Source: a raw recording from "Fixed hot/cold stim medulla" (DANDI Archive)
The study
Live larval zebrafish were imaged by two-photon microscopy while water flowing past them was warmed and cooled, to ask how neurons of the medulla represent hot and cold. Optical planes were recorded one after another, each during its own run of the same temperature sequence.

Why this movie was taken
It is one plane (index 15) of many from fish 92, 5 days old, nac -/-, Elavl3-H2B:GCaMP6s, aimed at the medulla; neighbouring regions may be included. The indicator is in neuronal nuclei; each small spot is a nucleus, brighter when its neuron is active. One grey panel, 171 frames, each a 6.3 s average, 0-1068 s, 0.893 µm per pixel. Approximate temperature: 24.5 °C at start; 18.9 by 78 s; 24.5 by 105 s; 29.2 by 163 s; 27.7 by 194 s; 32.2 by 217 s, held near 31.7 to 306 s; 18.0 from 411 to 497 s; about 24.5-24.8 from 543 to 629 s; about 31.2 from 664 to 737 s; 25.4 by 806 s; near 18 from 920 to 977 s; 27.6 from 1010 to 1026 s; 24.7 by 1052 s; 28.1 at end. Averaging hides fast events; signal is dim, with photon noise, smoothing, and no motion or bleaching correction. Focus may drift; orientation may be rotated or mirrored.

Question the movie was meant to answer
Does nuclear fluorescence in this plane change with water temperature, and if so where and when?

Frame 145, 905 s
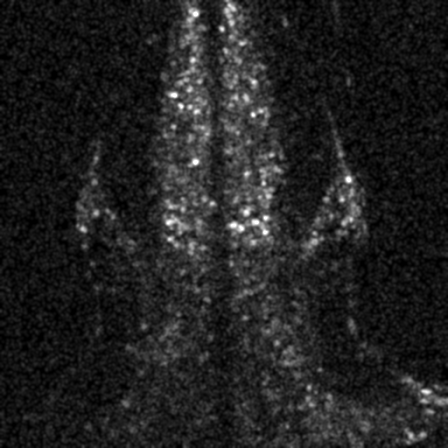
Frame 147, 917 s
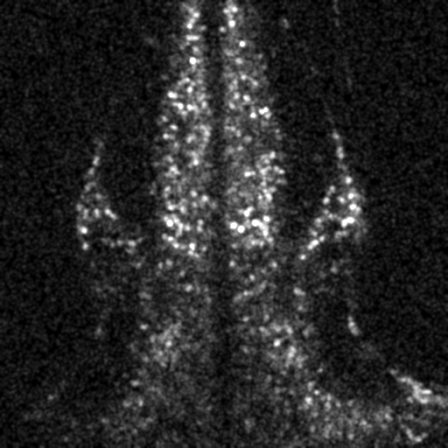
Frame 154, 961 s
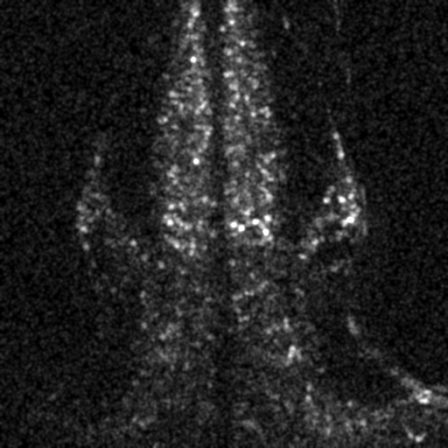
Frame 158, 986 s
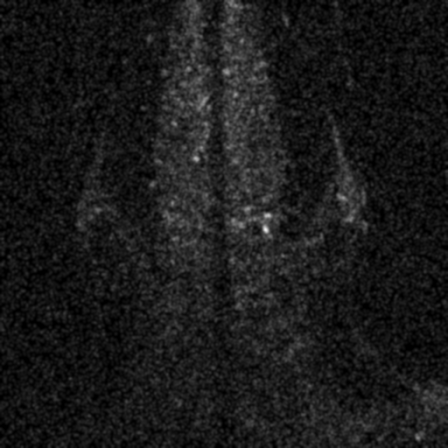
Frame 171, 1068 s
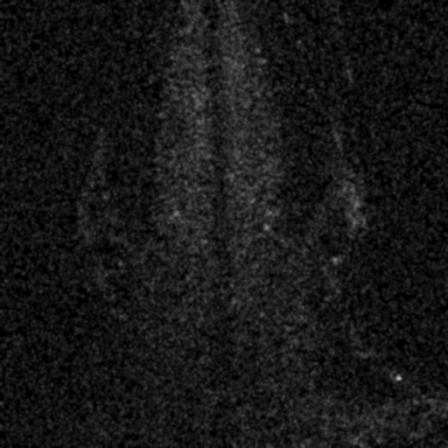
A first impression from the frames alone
Cold-recruited population shuts off as warming starts, while the water is still as cold as when it was active. Seen in frames: both columns are still full of bright nuclei at 974 s (18 °C), but at 986 s they are nearly uniform and dim, with the water only about 20-21 °C. At 905-911 s, cooling through about the same temperature, the same tissue holds many bright nuclei. The first cooling shows the same turn: dimming by 82 s and near baseline by 94 s, at about 22 °C. Inference: output depends on direction or history, not temperature alone. Warming may inhibit cold neurons, or adaptation during the hold may lower their threshold so that a small warming silences them. The first cooling had no hold, so adaptation alone explains that case poorly. A smooth cold threshold seen through a slow nuclear indicator should lag into warming rather than shut off early. The roughly 3 µm slide on warming and uncertain water temperature at the fish are the main confounds.

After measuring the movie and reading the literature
Cold-driven brain activity fades before rewarming ends it
In young zebrafish most nuclei that light up when the water cools have already faded while it stays cold, so their quick dimming on rewarming is not by itself evidence of a special 'warming' off-switch.

Tests that would settle this cannot be run here: no axial reference, no temperature at the fish, no slow-warming or small-step stimulus. What follows is limited to six recordings from three fish.

Seen: cooling to 18 °C lights up most detectable nuclei, and warming ends the signal within a few frames (177 at 974 s, 130 at 980 s, 85 at 986 s). The reader's sheet skipped 980 s, which made the turn look sharper. At frame 158 the water was already 3-4 °C above the hold, so 'still as cold' is not correct.

The signal had mostly faded earlier. In 250 of 259 cold nuclei here, and 1126 of 1334 across six movies, intensity late in the third hold was below its level at the peak. Comparing 986 s with 905-911 s compares an adapted population with a fresh one. In the first cooling, without a hold, nuclei in this plane are brighter on warming at 20-22 °C (100/130, 70/94, 50/64), the opposite of the claim; two other reliable recordings agree, two more have large image shift, and fish 72 does not agree.

Adaptation with lag, trained on the second episode, predicts the third warming turn (R2 0.83-0.93) better than a static threshold (0.20-0.54) in five usable movies; a warming term adds 0.01 in one and less than nothing in four. Against this reading: over the whole third episode static does as well in the main movie, and the warming term does better there (0.93 versus 0.86); held-out first episodes are often predicted poorly; the sixth movie fails; simple scaling holds in only 2 of 6 movies in episode 2. Sustained nuclei still show the claimed loop in 187 of 304, but a 5 s clock error reduces the main movie from 47/65 to 4/65.

Could the processing have made it? The 15-frame average spreads the turn over 6 s and hides its exact onset; smoothing mixes neighbours; missing motion correction allows focus change. In the main plane the nine non-cold nuclei dim with the cold ones, and other3 does not separate them; four movies do. None of this creates a fade over tens of seconds at constant temperature in six movies, although slow focus drift could contribute.

Nearest known work is PMC8996001, a broad cold calcium rise in larval hindbrain that falls on rewarming. What is left as new is the fade during an 18 °C hold and its consequence for matched-temperature comparison. The mechanism, including whether the rise is firing or calcium handling, is untested. Adaptation plus lag is my choice at about 70%.

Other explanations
1) Active silencing by warming / direction coding, about 15%. For: nuclei chosen as sustained on episode 2 alone still show cool>warm in episode 3 in 187 of 304 (main 47/65, other2 21/47, other3 22/35, other4 50/63, other5 15/48, other6 32/46); residual faster fall in main; warming term better for main's whole episode 3. Against: with a -5 s clock offset main falls to 4/65; no consistent gain from the term in the warming window; no-hold loop reversed in main. A slow-warming or small-step test is needed and cannot be run here.

2) Static threshold plus slow indicator, about 4% alone. For: fits episode 3 alone at R2 0.85-0.96 in five movies and predicts episode 1 at 0.80-0.92 in other2, other4 and other6 when trained on episode 3. Against: cannot fade at constant 18 °C; 0.34-0.76 on episode 2.

3) Focus shift, about 6% as main cause. For: shift follows temperature; in main the 9 non-cold nuclei dim as much as cold ones (median ratio 0.60 vs 0.55, 7/9 dim >20%), and other3 shows no separation (0.88 vs 0.89). Against: in other2, other4, other5, other6 non-cold medians are 0.90-0.95 and cold 0.65-0.73. Dimming >20% in the five other movies: 95/374 non-cold, 625/1075 cold. Some non-cold nuclei may be warm-driven, so this is an imperfect reference. Focus change in the main plane is therefore not excluded.

4) Clock/tissue temperature error, about 5% as sole cause: decides the sign of the loop in episode 3 but not the fade in the hold.

5) Non-specific cold calcium surge rather than sensory firing: about 35% as the nature of the rise (separate question); not separable here.

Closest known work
Nearest: PMC8996001 (opened, checks, passages and one 12,000-character section): 5-7 dpf elavl3:nls-GCaMP6s larvae, cooling to 11 °C gives a drastic calcium rise in pretectum and hindbrain which 'remained elevated' and dropped within 2 min after cold ended, slightly delayed relative to temperature; it also reports temperature-related drift. Left as new: at 18 °C the rise fades during the hold, and the matched-temperature loop depends on whether there was a hold.

PMC10310322 (opened, passages): H2B:GCaMP6s larvae with laser heating; adapting and derivative-like receptive fields, including a cooling-responsive cluster enriched in forebrain; scan stabilisation used against heating-induced expansion. Differs: heating, no 18 °C holds.

PMC7272120 (opened, passages): mouse cool-driven C-fibres suppressed by warming, with firing adapting to background. Different animal and level.

PMC4851551 (opened, passages): Drosophila cool cells rise on cooling and fall on warming. Different animal and level.

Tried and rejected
Registration first failed on a library argument and was rerun. In-sample fits (short optimisation, R2 static 0.44-0.69, rate 0.91-0.93, adapt 0.97-0.99, depression 0.90-0.93) were replaced by cross-episode prediction, which is weaker and mixed. Per-nucleus adaptation-loop correlation: rho -0.39, -0.26, -0.23 in other2, other3, other5 but 0.01, 0.05, 0.06 in main, other4, other6; not used as support. Sustained nuclei chosen within episode 3 show the loop in main, other4 and other6 but not in other2, other3, other5. Apparent decay at the turn mostly 4-12 s, with outliers to 26 s, has no independent indicator calibration. Duplicate frames and global dimming excluded.

